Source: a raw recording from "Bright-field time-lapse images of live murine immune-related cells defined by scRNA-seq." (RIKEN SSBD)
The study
The depositors filmed single live mouse cells, then isolated them with an automated cell picker and profiled them by single-cell RNA sequencing, which gave each cell its type. One set covers three cell lines (T cell, leukemia, hematopoietic progenitor); the other covers primary blood CD4+ T, CD8+ T and B cells.

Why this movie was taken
It is one of many recordings in a collection pairing label-free images with sequencing-defined cell types, and was not chosen for any event. This cell was typed as the leukemia line; the three lines were apparently imaged as a mixture (inferred from the file name). Greyscale bright field, Nikon Ti2-E inverted microscope, 20x objective, one focal plane; brightness is optical contrast and depends on focus, not a reporter. 30 frames, 1 min apart, 0 to 29 min. The field is a 32 x 32 µm crop, enlarged 4x to 0.08 µm per pixel, with fixed contrast. The crop appears re-centred on the cell in each frame (inferred), so travel across the dish cannot be read and surroundings may shift. Any other cell in view is of unknown type. No treatment is recorded; medium, temperature and substrate are unknown.

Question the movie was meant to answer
No specific question is stated; what do the shape, outline and internal texture of this cell look like over 29 min, and do they change?

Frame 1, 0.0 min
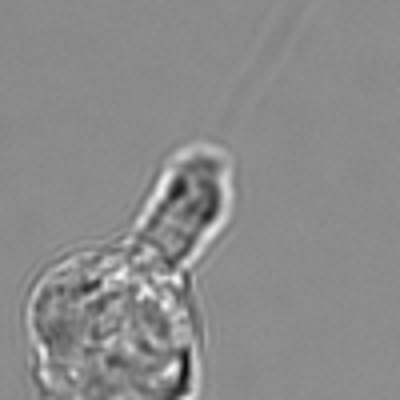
The system is a mouse leukemia-line cell, a blood-derived cell whose shape depends on an actin-myosin cortex under the membrane. In such cells, cortical tension favours a rounded form, while local actin assembly or pressure-driven blebbing pushes out a front and myosin contraction pulls in the rear. The nucleus normally fills much of the interior, with mitochondria, vesicles and granules around it. No stimulus is recorded, so the movie samples whatever shape changes this cell makes unprompted, to be set beside its transcriptomic identity.

At the start the part at the crop's centre is a stubby column roughly 5 µm wide and 8–9 µm long, with a smooth, blunt free end and a base joined to a larger, coarsely granular body about 13 µm across. A pair of faint, straight threads runs at least 12 µm beyond the free end, nearly in line with the column. Crawling leukocytes leave such retraction fibres behind them, so the column is probably the cell's tail (uropod), with the cell having moved the other way earlier. Dense material lies along both its flanks, including one compact spot; without a label I cannot say what it is. A curved dark line crosses the base, so a small, tightly attached second cell is an alternative. Both outlines are continuous, with no obvious sign of lysis.

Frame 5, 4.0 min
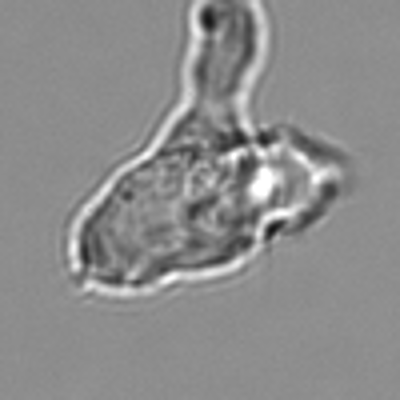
The large granular body is repeatedly rebuilding its margin while the column keeps its roughly 5 µm width, a division of labour typical of a polarised leukocyte with an active front and a stiff, myosin-held tail (uropod). At 1 min the cell presents a broad edge opposite the column, with thin, frayed sheets at its two ends, then draws in to a compact, folded form at 2 min. By 3 min a smooth lobe about 7 µm across bulges from one side, and by 4 min it is an irregular, ruffled projection while the body stretches the other way to about 22 µm overall.

Sheets that come and go within a minute fit branched-actin assembly and retraction; the round lobe could instead be a bleb or a raised ruffle. These lobes point in different directions, so the cell seems to be probing without one settled front.

The column joins the body through a smooth, tapering neck by 3–4 min, which strengthens the tail reading, although a tightly adherent neighbour remains possible. A compact dense body, about 1.5 µm across, sits near the free end at 1 min and again at 4 min, so it is probably carried there rather than being a passing fold.

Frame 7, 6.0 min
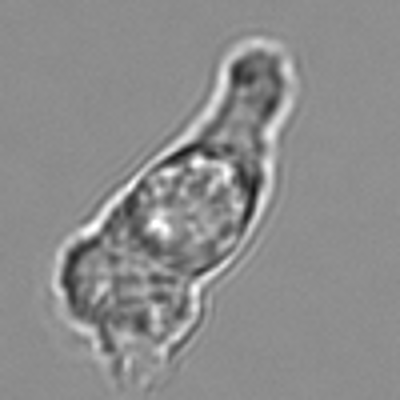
The cell has drawn its competing protrusions into one axis: a blunt tail, a granular middle, and a ruffling front directly opposite the tail. By 5 min the side ruffle has gone and the body is spread into an angular kite, with thin pointed sheets at its corners. By 6 min those corners are lost and the cell is a spindle about 29 µm long, fraying only at the far end from the tail. In other leukocytes, Rac-driven actin assembly at a dominant front and Rho-myosin contraction along the flanks reinforce each other this way; neither is measured here.

A rounded, granular region about 10 µm long sits behind a shallow waist, probably the nucleus with organelles around it, while folds crossing the front lobe suggest ruffled membrane. A round, refractile spot near the margin at 5 min could be a macropinosome or a ruffle's lensing.

The column stays continuous with the body as it reorients, strengthening the uropod reading. Whether the cell advances is hidden by re-centring.

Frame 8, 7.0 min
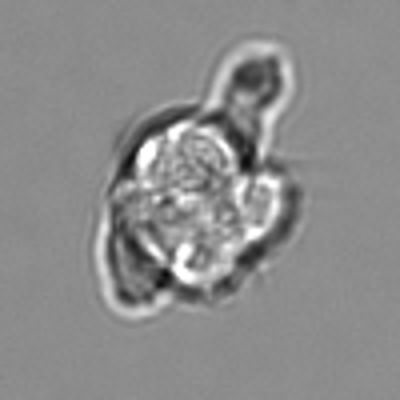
The cell has lost the extended front of a minute ago: the leading lobe has been drawn back, and the body has gathered into a compact mass about 15 µm across, shortening the whole cell from roughly 29 to 24 µm. Myosin contraction after front actin disassembles or loses its grip would explain so quick a collapse, though neither is measured here.

A smooth, blunt lobe still projects roughly opposite the tail. With the tail as reference it lies within the area the old front covered, so it is more likely the shrunken stump of that front than a new one. The body has instead swelled beyond its earlier outline on both flanks, as expected when contraction squeezes cytoplasm sideways. Rounded, strongly refractile lobes crowd one of those flanks; these could be pressure-driven blebs or ruffles folding upward. Their bright inner edges and dark surround suggest a thicker cell partly out of the focal plane, so the sharper texture need not mean new organelles.

The tail persists, slightly narrower, with the rounded, probably nuclear region now nearer its base. The front has therefore proved transient, while the uropod-like tail is more stable.

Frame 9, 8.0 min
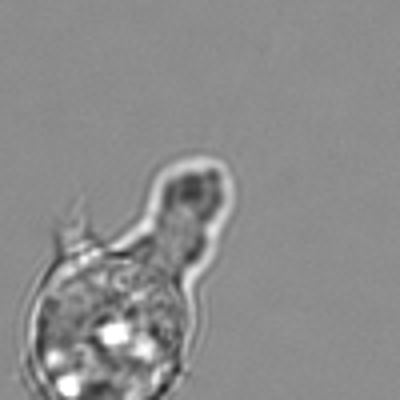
The large body has rounded up: in the part still in view, the flank lobes of a minute ago are gone and a smooth, nearly circular margin about 12 µm across replaces them. Cortical actomyosin tension drawing in the protrusions would do this, though weakened attachment could too. A tuft of thin spikes, 3–4 µm long, remains beside the column's base; these could be retraction fibres left by a withdrawn sheet or new filopodia. The far side is cut off, so a front there cannot be excluded.

Several highly refractile spots now stand out inside the body, possibly vacuoles, macropinosomes or lipid droplets. The tail keeps its contrast, so the focal plane has not shifted as a whole, but rounding raises the body and could create such spots by lensing.

The column keeps its width, blunt end and dense tip through this remodelling, and its outline still flares into the body, as a uropod would. A small, tightly attached second cell remains an alternative. The crop's return to the column does not help decide, since from 1 to 7 min it held the whole cell.

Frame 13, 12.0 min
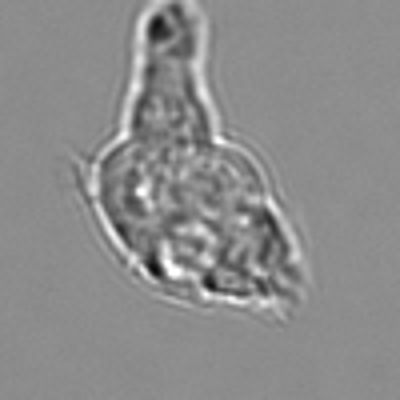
The cell has come out of its rounded state and rebuilt a tail-to-front axis, with the tail behaving as part of the same body. From 9 min the junction opens into a cone. By 10 min only a knob about 4 µm wide stays distinct, though contrast is weak in that frame and its edges may be slightly out of focus. By 11 min fine granular cytoplasm runs from body to neck with no visible boundary. By 12 min the neck is redrawn, about 10 µm long with sharp shoulders, as the body broadens beside it; local myosin tightening or sideways spreading could do this. This exchange of shape favours a uropod and weakens the second-cell alternative, though overlap is not excluded. The compact dense body stays in the tail tip throughout, and a faint thread trails beyond it at 10 min.

A frayed, folded protrusion appears opposite the tail at 11 min. By 12 min it has given way to a ruffled corner on one side and a thin sheet along the adjoining margin, so the front is again turning over by the minute, probably through branched actin. The large refractile spots faded as the body lengthened, so they probably reflected its thickness more than lasting vacuoles or droplets.

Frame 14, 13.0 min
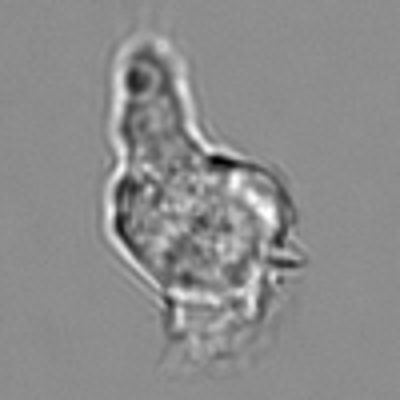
The cell has placed its widest sheet opposite the tail. In place of the ruffled corner and marginal sheet of 12 min, it now spreads a thin, frayed veil about 8 µm wide and 6 µm long. The coarse granules stop at a sharp line at its base, as expected if a dense branched-actin network keeps organelles out of a lamellipodium. On one flank a smooth, rounded lobe has swelled outward with a strongly refractile inner edge, and a spike about 3 µm long juts beside it. The lobe could be a bleb or an upfolded ruffle, so protrusion is not confined to one site and the front is not settled.

The sharp shoulders of the neck have softened into a taper, which further supports tail and body being one cell. Faint threads beyond the tail tip may be retraction fibres, which would mark it as a trailing rear, though translocation is hidden. A round, dense body about 1.5 µm across stays in the tail tip, perhaps a vesicle or granule carried there.

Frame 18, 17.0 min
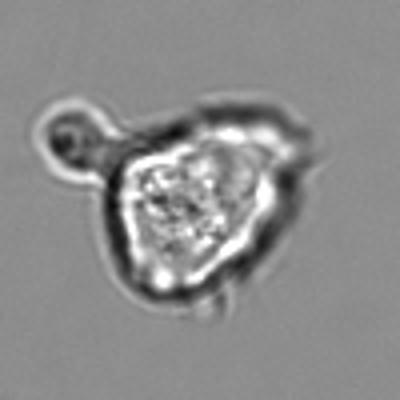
The cell has cycled from spreading to a rapid, whole-body contraction. At 14 min it spreads a ruffled sheet to one side of the tail base; by 15 min a smooth lobe bulges there, and by 16 min the body is broad and folded again. Within the next minute it gathers into a thick mass about 16 µm across, leaving only small projections, and the tail shortens from roughly 10 to 6 µm into a knob on a narrow neck. Cortical myosin contraction with loss of adhesion would explain this speed. The heavy rim appears around the body while the tail keeps its usual outline, so the body has grown taller rather than the focal plane having moved.

The tail also swings round by about 40° between 15 and 17 min, toward the line set by the new spreading beside its base, as a tail would if the body pulled off in a new direction. Cropping hides the far margin from 14 to 16 min. Threads beyond the tail tip kept their direction at 16 min as the tail tilted, supporting substrate-bound retraction fibres. The dense tip body persists. A curved boundary at the tail base from 14 to 16 min could be the edge of the nucleus or organelle mass, but keeps a second cell possible.

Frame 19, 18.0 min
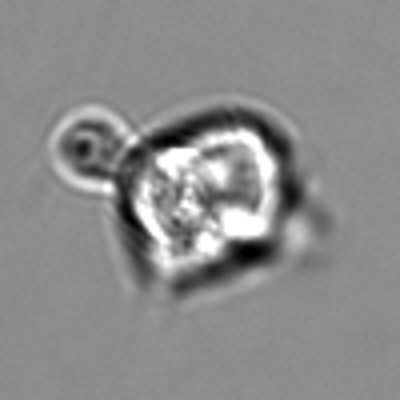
The cell holds its contraction for a second minute and compacts slightly further. The thick body is now about 15 µm across, and the corner and small knob that projected from it at 17 min have been drawn in. Sustained cortical myosin tension with weakened adhesion would fit. Saturated patches inside the body probably reflect steeper, folded surfaces and added height rather than new vacuoles. Protrusion has not stopped: a faint, blurred lobe about 3–4 µm long now emerges roughly opposite the tail, perhaps a ruffle or bleb above or below focus.

The tail has rounded into a bead about 5–6 µm wide, as a membrane-bound tail might when its axial pull relaxes, and it keeps swinging round. A curved line now crosses its base where continuous grey neck lay a minute ago. The same dark rim encircles the whole raised body, so the line is most simply the body's optical edge or a tightened neck, and it adds little to the second-cell alternative. The dense body persists in the tail, though farther from the tip, and the ring around it may be optical.

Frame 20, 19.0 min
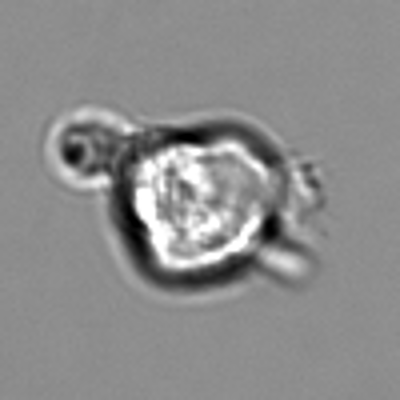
The cell stays contracted but begins to protrude again, on the side opposite its tail. The body has lost its angular corners and is now a rounder mass about 14 µm across, as expected if cortical tension still dominates. Two different protrusions have replaced the faint lobe of 18 min. One is a thin, frayed patch about 3 µm deep with fine, sharp texture, probably a small actin-rich lamellipodium near the substrate. The other is a smooth, blunt finger 4–5 µm long, blurred enough to lie off the focal plane; it could be a bleb or a ruffle seen edge-on. The body's refractile rim is interrupted facing the patch, perhaps where the surface slopes down toward it.

The tail's bead has reopened into a neck: granular material runs toward the body where the curved line crossed a minute ago, and the dense body lies closer to the tip. A neck that closes and reopens within a minute fits a tail tightening and relaxing on one cell, though overlap remains possible. Since 15 min the tail has swung through about 70°, so the cell's axis has turned a long way during this contraction.

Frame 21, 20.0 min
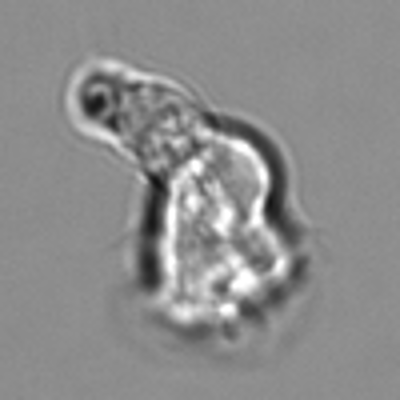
The cell breaks out of its three-minute contraction by redrawing its body: the rounded mass about 14 µm across becomes a bent column roughly 15–16 µm long and 10 µm wide. The whole cell, tail included, lengthens only modestly, to roughly 24 µm. The patch and finger of 19 min are replaced by a broad, lumpy front about 11 µm wide, with straight or bulging flanks behind it. Renewed actin assembly at one end with cortical tension along the sides would fit. The front's blur suggests folds lifted off the focal plane, and the faint arc beyond it could be a thin sheet or a halo.

Granular cytoplasm now fills the tail, which has lengthened to about 10 µm and widened toward its base, so material probably flowed in as the neck relaxed. The open base further supports one cell, and the dense body stays near the tip. A smooth, evenly grey region bulges from one flank; a similar area lay inside the body at 19 min, so it is perhaps the nucleus, though an organelle-free bleb would look alike. Fewer saturated patches fit a flatter cell.

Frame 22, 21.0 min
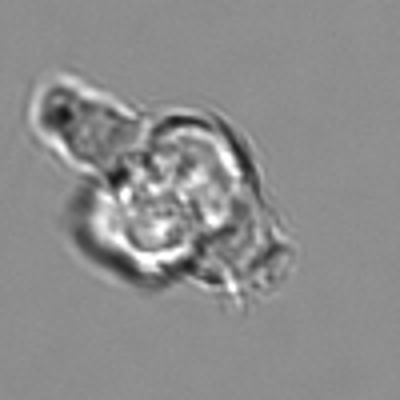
The cell has redrawn its front and straightened its axis: tail, body and a new protrusion now lie nearly in line, with the overall length still about 24 µm. The broad, lumpy front of 20 min has given way to a narrower, flatter lobe about 6 µm long, opposite the tail. Its low contrast and fine folds fit an actin-rich lamellipodium close to the substrate; the short spike beside it could be a filopodium or a retraction fibre.

Behind it, the body has gathered into a rounded, granular mass about 12–13 µm across, bulging on the flank that was straight a minute ago, probably under cortical tension. The tail has shortened to roughly 8 µm and lost much of its coarse granularity, so cytoplasm probably flowed back through the neck as its base tightened, though a focus change could mute granules. The dense body stays near the tip.

Granular texture now occupies the flank where I suggested a nucleus, so that reading is weakened: a refilled bleb fits as well, though the nucleus may have turned or been overlain.

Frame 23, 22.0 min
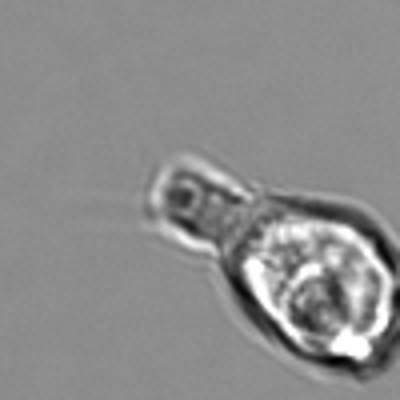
The cell has pulled in its thin front again and gathered into a taut, smooth pear that narrows into the tail. The folded lobe and spike of 21 min are gone from view, and the body is now about 12 µm wide and 15 µm long, so the withdrawn material was probably absorbed into it. Actin disassembly at the front with cortical myosin tension would explain this. The heavy, continuous rim suggests a taller body, partly out of focus; a small front beyond the clipped margin cannot be excluded.

A rounded area about 5 µm across, with a refractile arc, now lies inside the body. It could be part of the nucleus, a large vacuole or an infolded surface; one frame cannot decide.

The tail keeps its length and its dense tip body, and fine grey texture crosses an open neck, again favouring one cell. Faint threads trail beyond the tip at an angle to the tail, supporting retraction fibres and a trailing rear.

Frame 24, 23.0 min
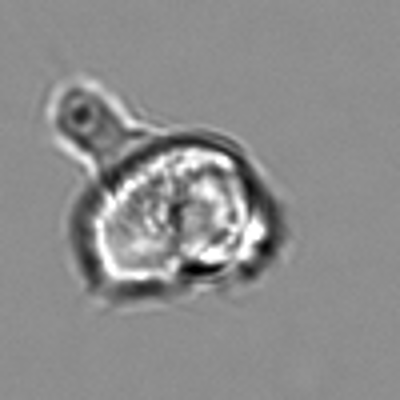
The cell gives up its pear shape and gathers into a broad mass set across the tail's axis, about 16 µm wide and 13–14 µm deep, while the tail shortens to about 6–7 µm. Cortical tension with relaxed axial pull could produce this, and some tail cytoplasm may have been drawn into the body. With the whole margin now in view, no broad front is seen. The side opposite the tail is flattened and notched, with a few small, refractile lobes at one corner, perhaps blebs or ruffles starting or being withdrawn.

A dark cleft runs inward toward that notch and the rounded area of 22 min is no longer distinct, so an infolded surface now seems likelier than a lasting vacuole, though a turned nucleus remains possible.

The dense body stays near the tail tip, but the body's dark rim crosses the neck where grey texture ran a minute ago. That rim runs right round the raised body, so it is probably the body's optical edge or a constriction at the neck, though a second cell is not strictly excluded.

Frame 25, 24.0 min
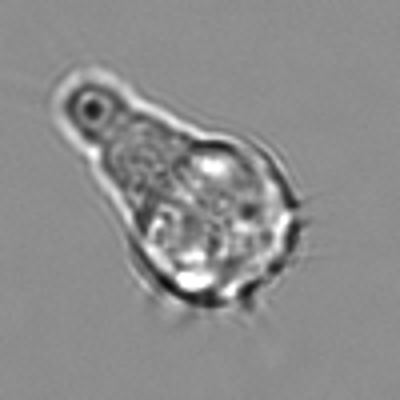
The cell relaxes its transverse contraction and re-elongates along the tail axis, from a broad mass to a rounded wedge about 23 µm long and 12–13 µm wide. The tail base has opened into a cone filled with fine granular cytoplasm, leaving only a knob about 4–5 µm wide at the end. Cortical tension in the body could have driven this material rearward as the neck relaxed, though resumed axial pull on an anchored tail would look similar. The dark rim that crossed the neck at 23 min is gone, so it was probably a transient constriction or an optical edge; the second-cell reading weakens again.

Opposite the tail, the notch and cleft have smoothed out, supporting an infolded surface. No broad sheet is present there, but fine spikes about 2–3 µm long radiate from the margin. They could be retraction fibres from a sheet withdrawn between frames, or new filopodia. The dense body remains in the tail knob, while refractile patches in the main body suggest it is still thicker than the cone.

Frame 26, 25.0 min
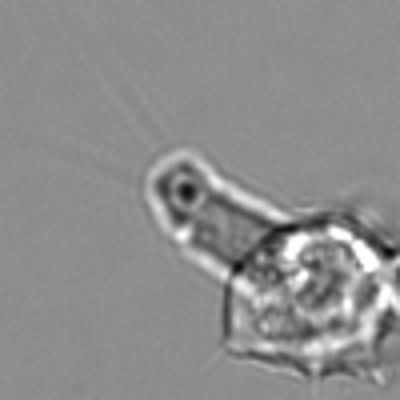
The cell has drawn the cone behind its tail back into a distinct stalk, about 5 µm wide and 9–10 µm long, while its body spreads sideways. The stalk keeps fine grey texture, but coarse granules now stop at a sharp, nearly straight line across its base. Cytoplasm was probably squeezed or drawn forward as the neck tightened. The line could be a constriction, the edge of the organelle mass or the taller body's rim; such lines have repeatedly come and gone, which fits a changing neck better than a standing contact between two cells.

Beside the base, the body has pushed out a smooth, granule-poor corner, and its margin runs in scallops between small points with fine threads. Cortical tension between adhesion points would produce such concave arcs. Diverging threads extend beyond the tail tip, one for at least 12 µm and nearly in line with the tail, another splayed out to the side. They strengthen the retraction-fibre reading, and their different directions fit a rear that has swung since the earlier ones were laid down. The dense body stays in the tip, while the cropped far side could hide a front.

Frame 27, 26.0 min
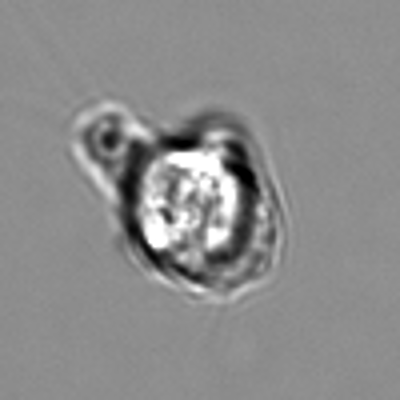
The cell contracts again, and within a minute the sideways-spread body becomes a compact mass about 13 µm across. The granule-poor corner and scalloped margin beside the tail base have been drawn in, as expected if cortical myosin tension overcomes adhesion at those points. The wide dark rim and saturated interior suggest a taller, rounded core about 9–10 µm across.

Opposite the tail, a thin granular fringe 2–3 µm wide remains outside this core. It could be flattened cytoplasm left near the substrate or a new sheet starting; its granules argue against a purely actin-filled lamellipodium. A blurred lobe on the adjacent shoulder could be a bleb or an upfolded ruffle.

The visible tail has shortened to about 5–6 µm, through retraction or because the thick body overlies its base. The straight basal line of 25 min is now part of a convex rim, making the taller body's edge a likelier explanation, and the tail's outer flank runs smoothly into the cell margin. Both favour one cell without excluding overlap. The dense body remains in the tip.

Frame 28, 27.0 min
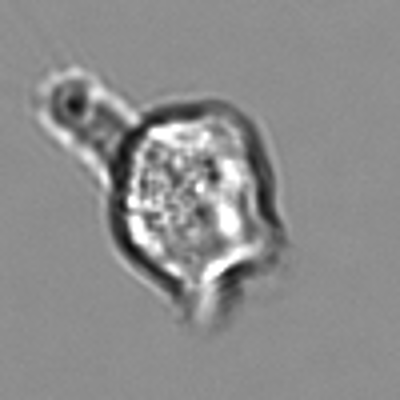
The cell relaxes its contraction and re-extends at both ends, from about 20 to 24 µm overall. The core of 26 min has broadened into a body about 14 µm across, and the shoulder lobe has merged into a smooth margin. Fewer saturated patches and finely resolved granules fit a somewhat flatter body, since the tail's own contrast has not changed.

Opposite the tail, the granular fringe has gone, so it did not grow into a stable sheet. Two blurred projections replace it, one a narrow process about 3 µm long, the other a short corner, with a concave, granule-poor edge between them. Cortical tension strung between two points of protrusion or adhesion would shape such an arc; their blur suggests ruffles lifted off the focal plane.

The visible tail is again about 9 µm long and 5 µm wide, so its shortening at 26 min was reversible or partly overlap by the body. The dense body stays near the tip. A dark rim still crosses the tail base, but it is the same rim that encircles the thick body, so it is weak evidence for a boundary between two cells.

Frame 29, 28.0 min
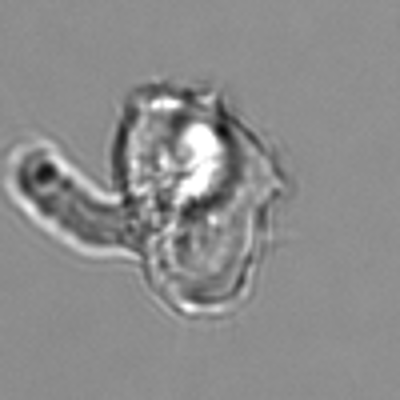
The cell spreads out of its compact form unevenly, flattening on one side while the other stays thick. Beside the tail base it now has a smooth, rounded lobe about 8 µm wide. The lobe's low contrast and fine internal detail suggest thin cytoplasm near the substrate, pushed out by actin assembly or by pressure from the contracted part. An oval outline within it could be the nucleus moving into the lobe, or a membrane fold. The adjoining thick dome, about 9 µm across with a saturated patch, probably remains under cortical tension. Between dome and lobe, a thin sheet ends in a pointed corner with a taut, straight edge, as expected if it is stretched to an adhesion.

The tail has lengthened to about 10–11 µm and bent, with its dense body still near the tip. Granules now run through its open base, and its outer flank joins the lobe's margin, so the dark rim at 27 min was more likely the taller body's optical edge than a cell boundary. This favours one cell, though overlap is not excluded.

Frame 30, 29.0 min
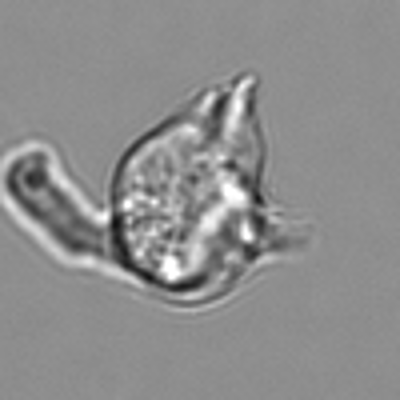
The cell ends the movie by evening out its lopsided spread while protruding at new sites. The thin lobe beside the tail base and the thick dome have merged into one body about 12 µm across, and the taut, pointed sheet is gone. The cell's footprint hardly changes and the large saturated patch has shrunk, so the thick dome has mostly flattened and shared out its cytoplasm; this is a redistribution more than another whole-cell contraction, although local tension may have drawn in the pointed sheet. Two refractile ridges, the longer about 4–5 µm, now rise from one flank, probably actin-rich ruffles or folds. Opposite the tail, a faint process about 4 µm long could be a starting front or a retracting remnant. The oval outline of 28 min is no longer distinct; a bright diagonal band now separates coarse granules from smoother material, perhaps a fold or a nuclear edge.

The tail stays about 10 µm long, with its dense body near the tip. A sharp rim again crosses its base, but it continues around the granular body, and the tail's outer flank runs on into a thin margin outside that rim, both favouring one cell. Over 29 min the body remodelled within minutes without a lasting front, while the tail persisted.

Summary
This cell, typed as a leukemia line, changes shape by setting local protrusion, probably actin-driven, against contraction, probably by cortical myosin; neither was measured. It makes short-lived fronts on a large granular body, while a stubby tail, probably a uropod, persists. From 1 to 6 min the body probed in several directions, then drew out into a spindle about 29 µm long, and by 8 min it had rounded up. By 12–13 min it had rebuilt a tail-to-front axis with a thin, frayed veil. From 17 to 19 min it stayed contracted while the tail swung round, then its body elongated at 20 min. It gathered again at 22–23 min, became a wedge at 24 min, compacted at 26 min, spread unevenly at 28 min and evened out at 29 min. The tail shortened to about 5–6 µm and recovered to about 10 µm, as its base pinched and reopened. Net travel is hidden by re-centring.

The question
The movie answers it partly. Shape and outline clearly change: a granular body with a column (0 min), a necked body with a ruffled corner (12 min), a bent body with a lumpy front (20 min), a smooth wedge with fine spikes (24 min), and a body with refractile ridges (29 min). The tail is the stable feature. Internal texture varies between coarse granules, finer cytoplasm and refractile patches. In the contracted frames the body's rim inverts and saturates while the tail's contrast stays constant, so the change comes mostly from a taller body rather than a shift of the whole focal plane; only the frame at 10 min looks generally weak in contrast. The nucleus was never securely identified. The tail base opens at 11, 20 and 24 min and granular cytoplasm fills it, and three other recordings of this line also show a knob-like or tapered tail in most frames, one with threads trailing from it. One cell is therefore much the likelier reading, though no membrane or DNA label proves it.

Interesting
1. Contraction and spreading recur (7–8, 17–19, 22–23 and 26 min), perhaps through pulsed Rho-myosin activity. The shape changes are certain, but the cause and any regular rhythm are not. In migrating T cells, Rho signalling governs both contractility and uropod stability (PMC2808253). Test with faster imaging, a RhoA sensor and myosin inhibition.

2. The tail swings by roughly 110° between 0 and 19 min, most of it between 15 and 19 min, and ends about 80° from its starting direction. Faint threads extend from near its tip in several directions, some at least 12 µm long, and they hold their line while the tail tilts. If they are retraction fibres, they could record earlier travel and turns. I am moderately confident. Test with uncropped tracking, a membrane dye and interference reflection imaging.

3. A dense body about 1.5 µm across stays in or near the tail tip, distinct from 1 min in most frames. It could be a vesicle, a lysosome or debris held in a uropod; endo-lysosomes do gather at the uropod of migrating T cells (PMC13503823). Its presence is fairly sure, its identity unknown. Test with lysosome, membrane and centrosome markers plus z-stacks; a DNA and membrane stain would also show whether the tail is a separate cell.

